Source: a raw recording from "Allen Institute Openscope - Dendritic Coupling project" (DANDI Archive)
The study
Awake head-fixed mice, free to run on a wheel, watch Gabor sequences and natural movies that become familiar and are later violated. A dual-beam two-photon mesoscope images two depths of visual cortex at once, to ask how apical dendrites and somata are coupled.

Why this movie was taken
It is one of many routine recordings, not chosen for its content and possibly uneventful. Male, 120 days, Cux2-CreERT2;Camk2a-tTA;Ai93, primary visual cortex; GCaMP6f in layer 2/3 pyramidal neurons brightens as calcium rises. Left: nominal 44 µm, aimed at apical dendrites (may include upper somata). Right: nominal 176 µm, aimed at cell bodies. Bright cells may ghost at the same spot in the other panel. Clip 0 to 50.12 s, 160 frames, each averaging 3 raw frames (9.5 Hz), about 0.3 s apart; brief events are blurred. Motion-corrected and denoised by the authors; fixed contrast per panel, so brightness is not comparable between them. No scale. Movies: 'flower' reversed 0.8-9.8 s; 'worms' reversed then forward 10.8-19.8; 'Touch of Evil' reversed 20.8-29.8; 'flower' forward then reversed 30.8-39.8; 'Touch of Evil' reversed then forward 40.8-49.8; blank between. Running (cm/s, 2.5 s means): 0 0 51 28 53 7 52 47 46 0 41 12 0 25 51 56 31 0 0 0.

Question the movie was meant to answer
Does activity in each plane, and the relation between planes, vary with expected or violated visual input, or with running?

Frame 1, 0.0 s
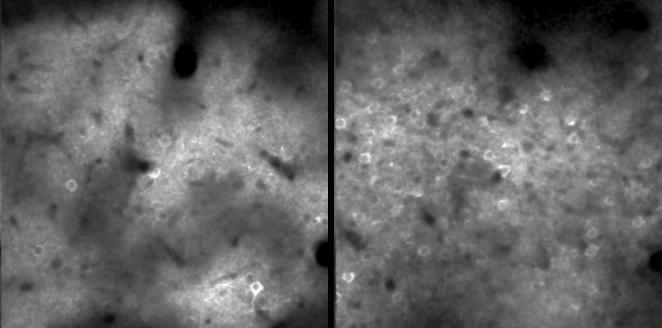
Layer 2/3 pyramidal neurons of primary visual cortex receive mainly feedforward and local input on their basal dendrites and somata, while their apical tufts near the surface also collect feedback from higher areas. Dendritic depolarization and somatic spiking both let calcium in, so GCaMP6f can report each compartment, though neuropil signal mixes many fine processes. The experiment asks whether the two compartments stay coupled when familiar movies are reversed, and how running, which usually raises arousal and gain in mouse V1, shifts both.

In the deeper plane, many cell bodies appear as rings because the indicator fills cytoplasm and is largely excluded from the nucleus. The shallow plane is mostly finely textured neuropil, probably tufts and other labelled processes, with a few ring-shaped cells, including one strong one with a short process; these suggest the plane reaches uppermost layer 2, although ghosting could contribute to some. Blood vessels, which lack indicator, leave dark holes and streaks, and large surface vessels probably shade the dim edges.

The screen is blank and the mouse is stationary, so this is a resting reference. A few somata outshine their neighbours, but one frame cannot separate firing from strong expression or steadily high calcium.

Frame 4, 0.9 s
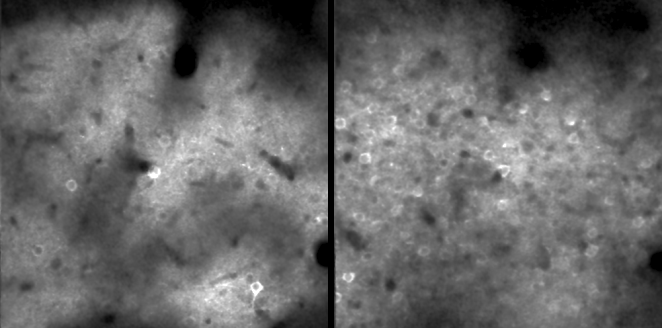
One shallow layer 2/3 cell fires against a slight lift of the whole network. The compact cell body beside the small central vessel brightens in the latest frame after holding steady before it. This probably reflects a short burst of spikes letting calcium in through voltage-gated channels, since GCaMP6f rises quickly and one such frame could contain several action potentials. The deeper plane shows no matching rise at that spot, so ghosting from a deep cell is an unlikely source.

The reversed "flower" movie begins at about 0.8 s, and V1 neurons typically respond within about a tenth of a second, so a visual onset response is possible. One cell on one trial cannot separate that from spontaneous firing. The mouse is still, so running is not a likely cause. Neuropil in both planes also rises by about 3% between 0.3 and 0.9 s. That could be summed weak input and spiking at onset, but a change this small and shared by both planes could equally come from the illumination or slight focus drift. Deep somata keep their relative brightness, including the brightest ones, which fits stable expression or sustained calcium better than new firing.

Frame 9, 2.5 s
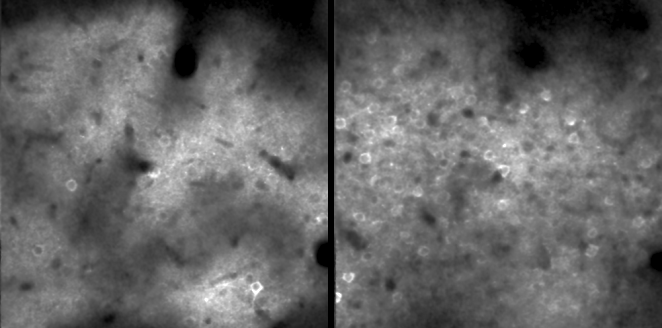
Three structures follow separate calcium time courses while the reversed "flower" movie plays and the mouse stays still. The shallow cell beside the small central vessel is still raised at 1.3 s and back at rest by 1.6 s, which supports the earlier reading of a brief burst: once spiking stops, pumps and buffers clear calcium and GCaMP6f releases it within a fraction of a second. A small shallow process in the bright neuropil near the oblique vessel flares at 1.3 s and fades by 1.9 s.

In the deeper plane, a soma at the tissue edge nearest the shallow panel brightens from 0.9 s to a saturated peak near 1.9-2.2 s, then eases but remains raised. This slower climb probably reflects repeated spiking whose signals add up. Its heart-shaped bright neighbour holds steady, which argues against tissue motion as the cause.

The small neuropil rise after movie onset lasts to 1.9 s and is gone by 2.2 s in both planes, so any onset response of the population is weak and brief. Single cells may be movie-driven, but one trial cannot show that. Activity is sparse, as is typical of layer 2/3. These are different cells, so their timing says nothing about dendrite-soma coupling.

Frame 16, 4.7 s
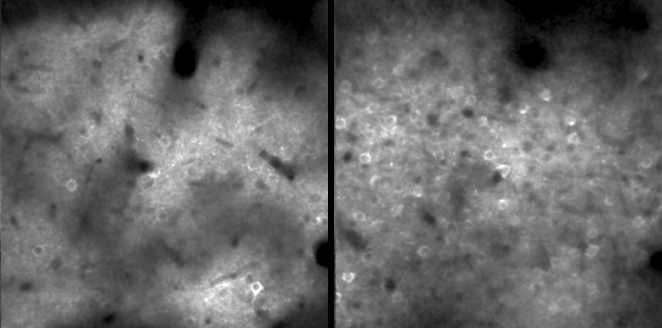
The deeper edge soma's calcium episode runs down, while a shallow process and a shaded patch begin to brighten slowly. The soma has lost about half of its peak signal by 2.8 s and is back to its resting ring by 4.1 s, while its bright neighbour does not change. This supports the earlier reading of repeated spiking: a decline stretched over nearly two seconds is slower than GCaMP6f after a few spikes, so firing probably tapered off rather than stopping at once.

In the shallow plane, a thin segment beyond the oblique vessel becomes faintly visible from about 2.8 s, and a patch in the shaded tissue on the opposite side rises with it by a small amount. Both could be dendrites taking in a little calcium from sub-maximal input or scattered spikes. The mouse is still, so running does not explain this start.

Most deep somata keep their rings and relative brightness, and the neuropil in both planes has returned to its pre-movie range apart from small drifts. The reversed "flower" movie is therefore not driving a visible, sustained population response. Without paired dendrites and somata, this says nothing about coupling.

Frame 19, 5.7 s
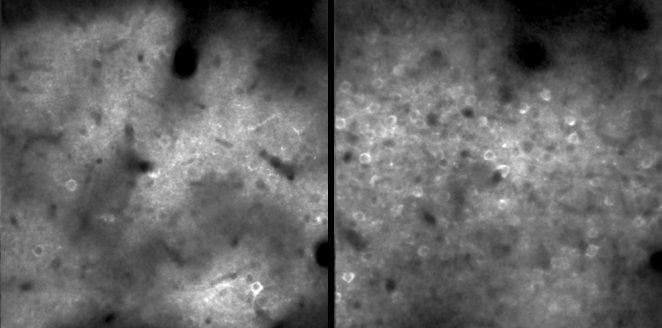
Several thin processes in the shallow plane brighten together: two arms of a branched segment beyond the oblique vessel and a small patch in the shaded tissue on the opposite side. Their slow rise, present since about 3 s, turns steep between 5.4 and 5.7 s. Their shape suggests dendrites of labelled layer 2/3 cells. Calcium could enter them through back-propagating spikes or local dendritic depolarization, and these frames cannot tell which.

The mouse, still until 5 s, averages 51 cm/s over the next 2.5 s, so running probably starts around now. Locomotion raises V1 responses in other work, although simple VIP-cell disinhibition explains this in darkness better than during visual stimulation [PMC5946730]. Running could have boosted the late, steep part of this signal, but not its faint beginning in the still animal; the movie itself is an equally good candidate for both. Movement could also tilt processes into focus, but neither plane shows a measurable sideways shift here, and the strong shallow cell and surrounding texture stay stable, so a large focus change is unlikely.

Deep somata show no matching surge, but their links to these dendrites are unknown, so this is not evidence of uncoupling.

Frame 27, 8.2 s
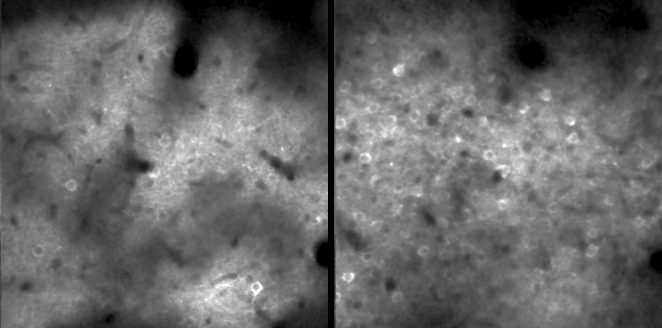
A few deep-plane neurons fire together after the shallow dendritic episode has ended. The branched shallow segment stays bright at 6.0 s, fades by 6.6 s and is nearly lost in the neuropil by 6.9 s, while the patch in the shaded tissue also fades. If the mouse is still running, as its 51 cm/s average suggests, locomotion did not hold these processes active. A transient calcium entry fits, although a brief tilt in focus at running onset remains possible.

Between 7.3 and 7.9 s, a previously dim soma and a smaller compact structure, perhaps a soma cap or an apical trunk in cross-section, brighten strongly, and a nearby ring-shaped cell brightens more weakly. All are lower by 8.2 s while their neighbours hold steady, which points to short spike bursts rather than movement. Shared drive from the reversed "flower" movie, running-related gain or chance could each align them. A faint shallow point appears near the main soma's lateral position, but without a traced dendrite it cannot be taken as coupling.

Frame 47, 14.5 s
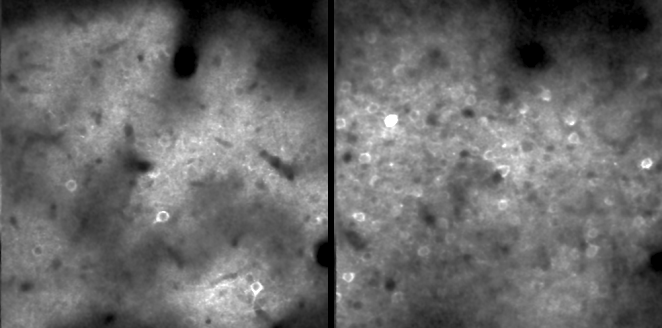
A set of deep layer 2/3 neurons fires as "flower" ends, and shallow cells then take over during "worms". The brightest deep soma goes from a faint ring at 9.8 s to saturation at 10.1 s, within about 0.3 s of the screen going blank, and two or three other deep cells join by 10.4 s. Such timing suggests a response to movie offset, although the mouse is running fast (53 cm/s on average) and one trial cannot exclude chance. The small cells are near rest by 11.3 s; the bright one is still a bright ring then and a faint one by 12.3 s, as expected when spiking ends and calcium is cleared. A tiny shallow spot flares slightly earlier, from 9.5 s, before the movie has ended.

During reversed "worms", two shallow cell bodies brighten near 12.0 and 12.6 s, one with a short process, and a third, ring-shaped one climbs from 12.3 s to a plateau from 13.9 s, suggesting repeated spiking. By 14.2 s a different deep soma and a distant one saturate, although running averages only 7 cm/s over 12.5-15 s, so these bursts do not require sustained fast running.

Neuropil varies by only a few percent. The brightest deep cells have no matching shallow signal, arguing against strong ghosting; their dendrites remain untraced.

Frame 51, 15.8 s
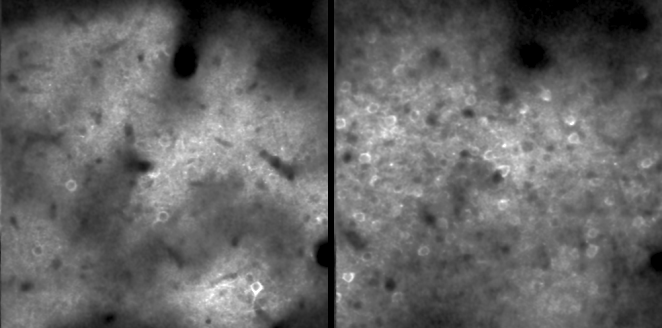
The co-active set from 14.5 s shuts down over about a second, and a few other deep structures flare briefly as it does so. The saturated deep soma shows its dark nucleus again by 14.8 s, confirming that the filled look was display saturation, and is a modest ring by 15.8 s. The distant deep soma falls faster still and is almost at rest by 15.1 s, while the shallow ring-shaped cell, whose dendrite stays visible, holds its signal to 14.8 s and then fades. Another deep soma, already active at 14.5 s, peaks at 14.8 s and stops. This staggered decline suggests each cell's spiking ended separately, leaving calcium to be cleared.

Two irregular deep structures peak around 15.1 s and are weak by 15.4 s. One is a crescent, probably a grazed soma edge; the other is a mottled patch that could be soma or dendrite. Their firing is brief either way.

Running averages 52 cm/s from 15 s, and "worms" probably turns forward near 15.3 s, yet neither plane shows a broad rise: neuropil, slightly up during the bursts, falls back by 15.4 s. Most of the decline precedes the turn, so the turn did not cause it.

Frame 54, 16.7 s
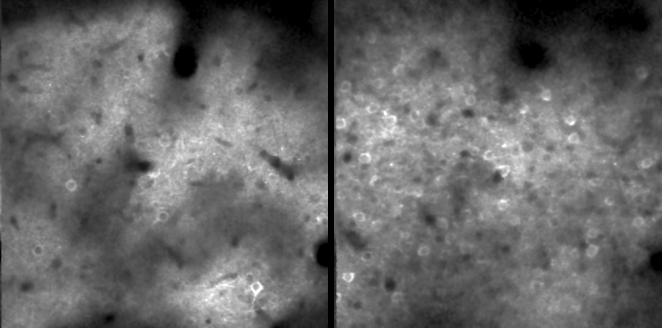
Layer 2/3 stays near its baseline, with calcium still clearing from earlier bursts and only small new signals appearing. The shallow ring-shaped cell that climbed during reversed "worms" is close to its earlier level by 16.7 s, consistent with falling spike rates and continuing calcium removal.

Against this decline, a compact spot just outside the rim of the deep soma that saturated at 14.2-14.5 s brightens at 16.4 s and more strongly at 16.7 s, while the soma's own ring, still dimming until now, changes little. The spot could be a proximal dendrite of that cell, or a process of a neighbour that merely passes close by. Without a traced connection, it is not evidence of a dendritic event independent of the soma.

The mouse averages 52 cm/s here and "worms" is probably running forward, yet most somata and the neuropil in both planes hold steady. Neither fast running nor the movie's direction change has produced a population-wide rise, although weak gain changes could be missed.

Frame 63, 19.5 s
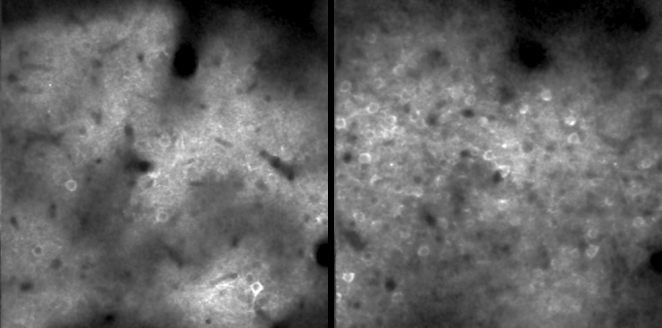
One deep layer 2/3 neuron fires a strong, brief burst while the rest of the population stays sparse. Its soma is a modest ring at 17.0 s, nearly saturated by 17.3-17.7 s and a ring again by 18.3 s, then dims further by 19.5 s. This rapid rise and fall suggests a few closely spaced spikes, followed by calcium extrusion and buffering. No shallow signal appears at its lateral position, arguing against visible ghosting. The crescent-shaped deep soma that flared at 15.1 s fires again briefly at 18.3-18.6 s.

In the shallow plane, a tiny point far from the main neuron brightens more slowly from 18.3 s, is clearest at about 19.2 s and is weaker by 19.5 s. It could be a thin dendrite in cross-section, a spine or an axonal bouton. At 19.5 s the shallow ring-shaped cell that fired during reversed "worms" starts to brighten again, just before the movie ends; the same cell returning within the same movie makes a response to its content plausible.

Running stays fast (about 47 cm/s on average from 17.5 s), yet the neuropil shows no broad rise. Neither running nor forward play has visibly recruited the population, and no traced pair tests coupling.

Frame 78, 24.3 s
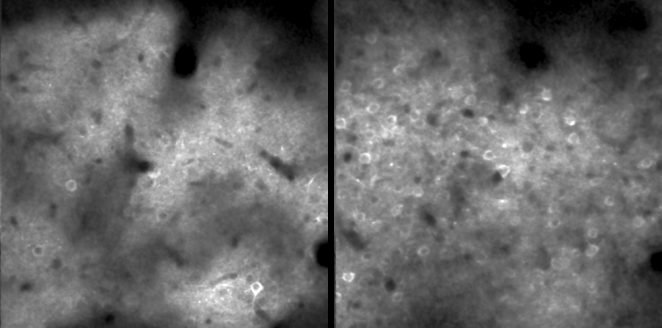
Deep layer 2/3 neurons fire in sequence around the start of "Touch of Evil". The soma that saturates at 20.2 s, during the blank, is the same cell that fired when "flower" ended; again it starts within about 0.3 s of the screen going blank, and a small companion active then joins it again. Two such repeats make an offset-linked response more likely than chance, though the mouse was running fast both times. After movie onset, a second soma saturates abruptly at 21.1 s, and a cell near the edge facing the shallow panel follows at 21.4 s; these fit onset responses. A third cell rose earlier, in the blank.

A short deep process, probably a dendrite, appears by 22.4 s, peaks at 23.3 s with a thicker end and fades by 24.3 s. A ring-shaped soma just beside the blank-active one bursts at 23.0 s, too far from that process to be its evident parent.

At 24.0-24.3 s a thin shallow process near the edge facing the deep panel, faintly raised since about 21 s, brightens. It lies beyond the end of the oblique vessel, well away from the branched segment active at 5.7 s, so it is a different dendrite or axon. Running averages 0 cm/s from 22.5 s, so these late signals need no locomotion.

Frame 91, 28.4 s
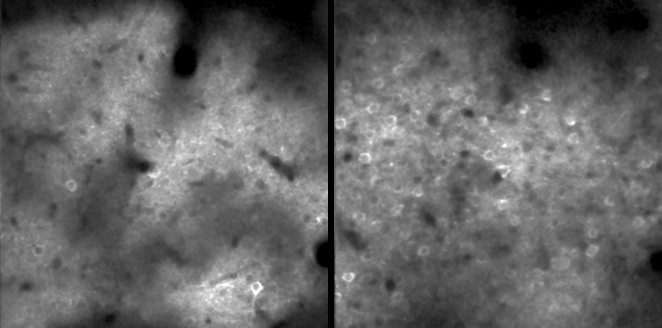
The shallow process's calcium episode ends quickly, and layer 2/3 then falls almost silent as "Touch of Evil" continues in reverse. The thin process, distinct at 24.3 s, has largely faded by 24.9 s and does not return. The fade fits calcium being cleared after a brief event. The ring-shaped deep soma that burst at 23.0 s fires once more, more weakly, at 25.2 s and is back to baseline by about 26 s; a repeat within two seconds suggests it follows something in this part of the movie, or simply that it remains excitable.

After that only tiny, single spots flicker, although running averages 41 cm/s from 25 to 27.5 s. Renewed running therefore recruits neither the faded process nor the population.

By 28.4 s the neuropil of both planes is about 1-2% dimmer than at 27.7 s, along with some rings and the process of the strong shallow cell. A fall in overall activity as the mouse slows is possible, but a small focus or illumination change would look the same; no sideways shift of the tissue accompanies it. No paired dendrite and soma can be followed, so coupling remains untested.

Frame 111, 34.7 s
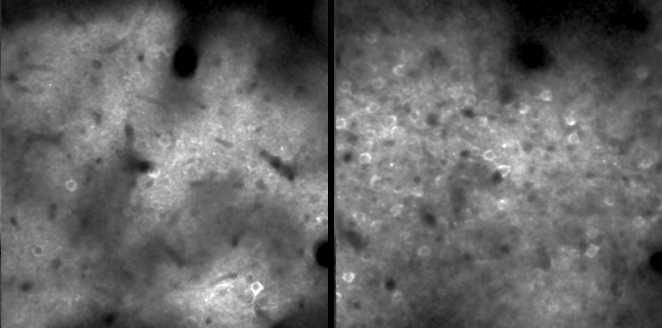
A deep layer 2/3 neuron that fired in reversed "flower" fires again now that the same movie plays forward. Its soma, near the dim tissue border, is inconspicuous at 31.5 s, saturates at 32.5 s and is back near baseline by 33.1 s, as expected when a few spikes are followed by calcium clearance. It is the soma that burst at 7.9 s. If reversed play runs the whole clip backward, that burst came about 1.9 s from the clip's starting end, and this one comes about 1.7 s into forward play, so the cell may respond to the same scene in either direction. Two events cannot prove it. Running averages 0 cm/s until 32.5 s and then 25, so it is not clearly needed. Nothing matching appears in the shallow plane.

The crescent-shaped deep soma brightens in two steps, at 31.8 s and 32.8-33.4 s, and drops back at 33.7 s. Such quick, reversible changes fit spike bursts better than a focus shift. A compact structure elsewhere flares with its second step.

At the preceding blank, with the mouse still, the soma that fired in the two earlier blanks stays silent. Neuropil, lowest around 30.6 s, recovers by 1-3% after onset in both planes, too little to call a clear population response.

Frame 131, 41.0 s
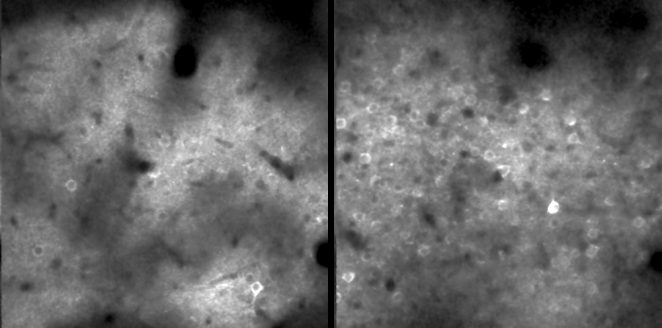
Two deep layer 2/3 neurons fire strong bursts, and the shallow branch of early "flower" becomes active again. The flower-responsive soma near the dim border first fires weakly at 36.3 s. The crescent-shaped soma then saturates at 37.8 s, is a bright crescent at 38.8 s and is near baseline by 40.0 s, as expected when spiking stops and calcium is cleared.

In the shallow plane, the branch beyond the oblique vessel rises gradually from about 36.9 s, before the crescent's burst, and the patch in the shaded tissue joins at 38.5 s; both peak near 38.8 s and fade by 40.0 s. They are the same pair, in the same shapes, as at 5.7 s, again slow in the branch and late in the patch. Both episodes fall in "flower" played backward and in fast running (56 cm/s now), so movie content and locomotion remain entangled. The branch began first, so the crescent cell's burst did not start it.

The second soma lights up at 40.3-40.7 s, in the blank, and saturates by 41.0 s; "Touch of Evil" therefore did not trigger it. It is the cell that fired in the blanks near 10 and 20 s. Three of four blanks now carry its burst, all with running, and the exception came while the mouse was still.

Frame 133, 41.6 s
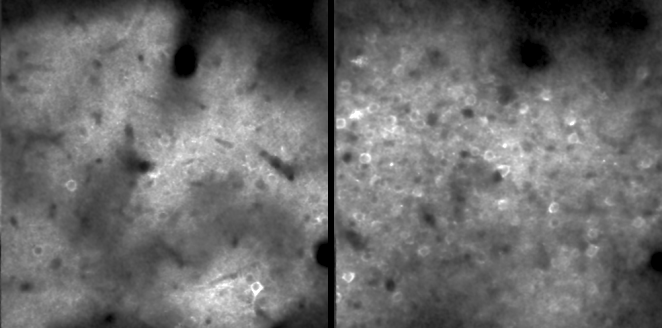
Activity passes from the blank-active neuron to movie-onset cells within about half a second of "Touch of Evil" starting. That soma is still bright at 41.3 s but a modest ring with a dark nucleus by 41.6 s, so its spiking has probably stopped and calcium is being cleared.

Meanwhile, two irregular deep patches near the edge facing the shallow panel brighten together by 41.3 s and persist at 41.6 s. The stronger lies over a faint streak already present at 41.0 s and also flared about 0.6 s after the previous start of "Touch of Evil", so a response to the opening of the reversed clip is likely; it also fired once near 10.6 s, so it is not exclusive to this movie. Without clear rings, the patches could be dendritic segments or grazed soma edges. At least one small, dim structure elsewhere flashes at 41.3 s only. Surrounding rings hold steady, arguing against a focus shift.

The neuropil of both planes rises by about 3% between 41.0 and 41.6 s. This may be the summed weak response of many processes at onset, but both planes share it, so an optical cause is not excluded. Running averages 31 cm/s here, so movie and locomotor effects cannot be separated.

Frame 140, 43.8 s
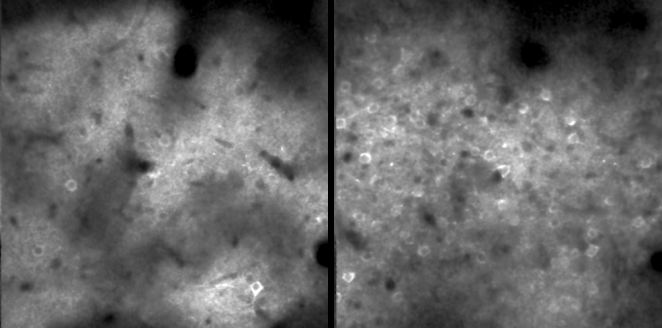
As reversed "Touch of Evil" continues, deep structures that fired in its earlier showing fire again. The two irregular patches fade together by 41.9 s. A short deep process then brightens at 42.2 s, peaks at 42.6 s and fades after 42.9 s. It is the same process that peaked at 23.3 s, 2.5 s into the earlier showing; now it peaks about 1.8 s in. The ring-shaped soma beside the blank-active one, which burst at 23.0 s, also repeats, peaking at 42.6 s. Both times the mouse averaged 0 cm/s or was slowing, so a shared movie-driven input is the simplest account, with the difference in latency leaving some doubt.

Two further somata fire only in this showing: one at 42.2 s, and one beside a dark vessel that saturates at 42.9 s, is a ring by 43.2 s and is near its earlier level by 43.8 s. The process brightened while this last soma was quiet, and it had also brightened at 23.3 s without it, so back-propagation from this soma is not its cause. Its own parent remains untraced.

Neuropil stays about 2-3.5% up in both planes until 42.9 s and then falls back with the bursts. The thin shallow process active at 24.3 s brightens weakly again at 44 s, beginning at 43.8 s.

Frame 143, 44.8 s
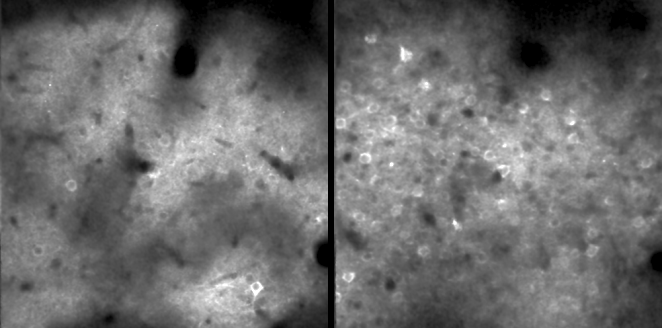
A small set of deep layer 2/3 neurons begins firing almost together late in reversed "Touch of Evil". Between 44.4 and 44.8 s a triangular soma, until now only a faint outline, brightens strongly, while a compact patch near it and a ring-shaped cell closer to the dim tissue border rise more weakly. Such a fast onset fits short spike bursts letting calcium in. A small tapered structure far from them starts earlier, already clear at 44.4 s; without a ring, it could be a dendrite or the edge of a soma. The patch and the tapered structure also flickered weakly near 23 s in the earlier showing.

Surrounding rings keep their shapes, arguing against a focus shift, while the neuropil of both planes rises by about 2.5% for this moment and then eases, so a weak, wider activation may accompany the bursts. Running averages 0 cm/s, so this co-activation did not need sustained running, and it precedes the probable turn to forward play near 45.3 s. A shared response to a movie feature is plausible, as is chance.

In the shallow plane, a tiny point, perhaps a thin process or bouton, rises from about 44.1 s and strengthens. It lies away from the active deep structures laterally, so its timing alone does not show coupling.

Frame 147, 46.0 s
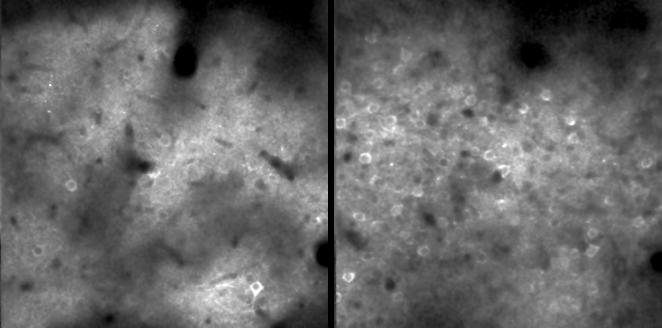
The co-active set of deep layer 2/3 neurons shuts down within about half a second, with the smallest structures clearing first. The compact patch has sunk into the neuropil by 45.1 s, when the tapered structure is only a small remnant and the ring-shaped cell near the dim border is already weaker. The triangular soma stays bright at 45.1 s, then is a faint outline by 45.4 s. Small volumes clear calcium quickly, but the soma may also simply have spiked longer. Surrounding rings hold steady, so these are separate calcium declines rather than a focus shift.

Most of this decline precedes the probable turn to forward play near 45.3 s, and no new somatic burst or neuropil rise follows it; the mouse remains still.

In the shallow plane, the tiny point persists and a second joins it nearby by 45.4 s, staying visible at 46.0 s. They could be boutons or varicosities on one thin process, probably active together. Their signal outlasts the deep bursts, so nothing here links the two planes.

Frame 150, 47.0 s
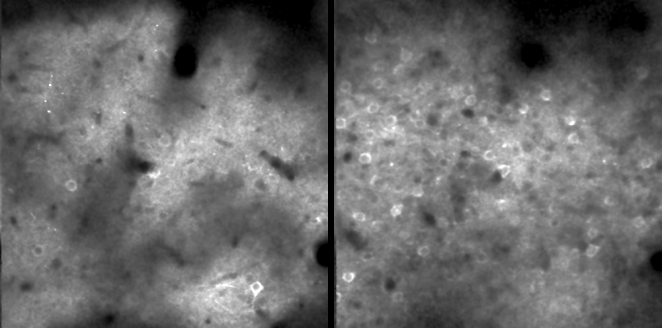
A thin process in the shallow plane is probably recruiting calcium along more of its length, while one deep layer 2/3 neuron begins a burst. The two persistent points stay bright and further points join them by 46.7-47.0 s, forming a loose beaded row. This strengthens the earlier reading of varicosities on one process, and an axon with boutons is now more likely than a smooth dendrite. Cux2 labelling is not confined to V1, so it could be a local or a feedback axon. Calcium sustained for over two seconds suggests repeated spikes.

In the deeper plane, a modest ring-shaped soma is steady through 46.7 s and brightens sharply by 47.0 s, as expected when a few spikes open voltage-gated calcium channels. Its neighbours hold steady, and the shallow plane shows nothing at its lateral position.

The mouse averages 0 cm/s, and this onset comes about 1.7 s after the probable turn to forward play, so a later movie feature or spontaneous firing is likelier than running or the turn itself. The beaded row started earlier and lies elsewhere, so it shows no coupling.

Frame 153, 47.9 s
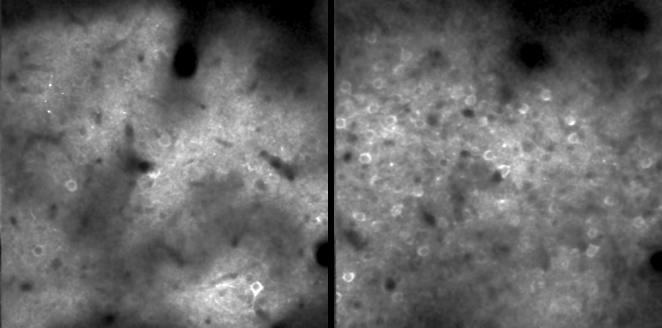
The deep layer 2/3 neuron that began firing at 47.0 s completes a brief burst. Its soma saturates by 47.3 s, is back to a mottled outline by 47.6 s and is dimmer at 47.9 s. Such a quick rise and fall fits a few closely spaced spikes, then buffering and extrusion of calcium. A few other deep cells brighten weakly for the same one or two frames, and the neuropil of both planes peaks at 47.3 s, about 2-3% above its level at 46.3 s, before dropping at once. The burst thus coincides with a slight, brief lift of the wider network, or with a shared optical fluctuation.

In the shallow plane, the beaded row stays active. Its two original points hold their brightness to 47.9 s, while the later-recruited ones dim by part of their rise but remain visible. If these are varicosities on one axon, firing continues and the sites differ in calcium entry, clearance or indicator content; separate fibres are also possible. Several isolated shallow points far from the row also crest at 47.0-47.3 s, so more than one process is active.

Running still averages 0 cm/s. The soma's decline and the row's partial dimming overlap, but the structures have no traced link, so this is not coupling.

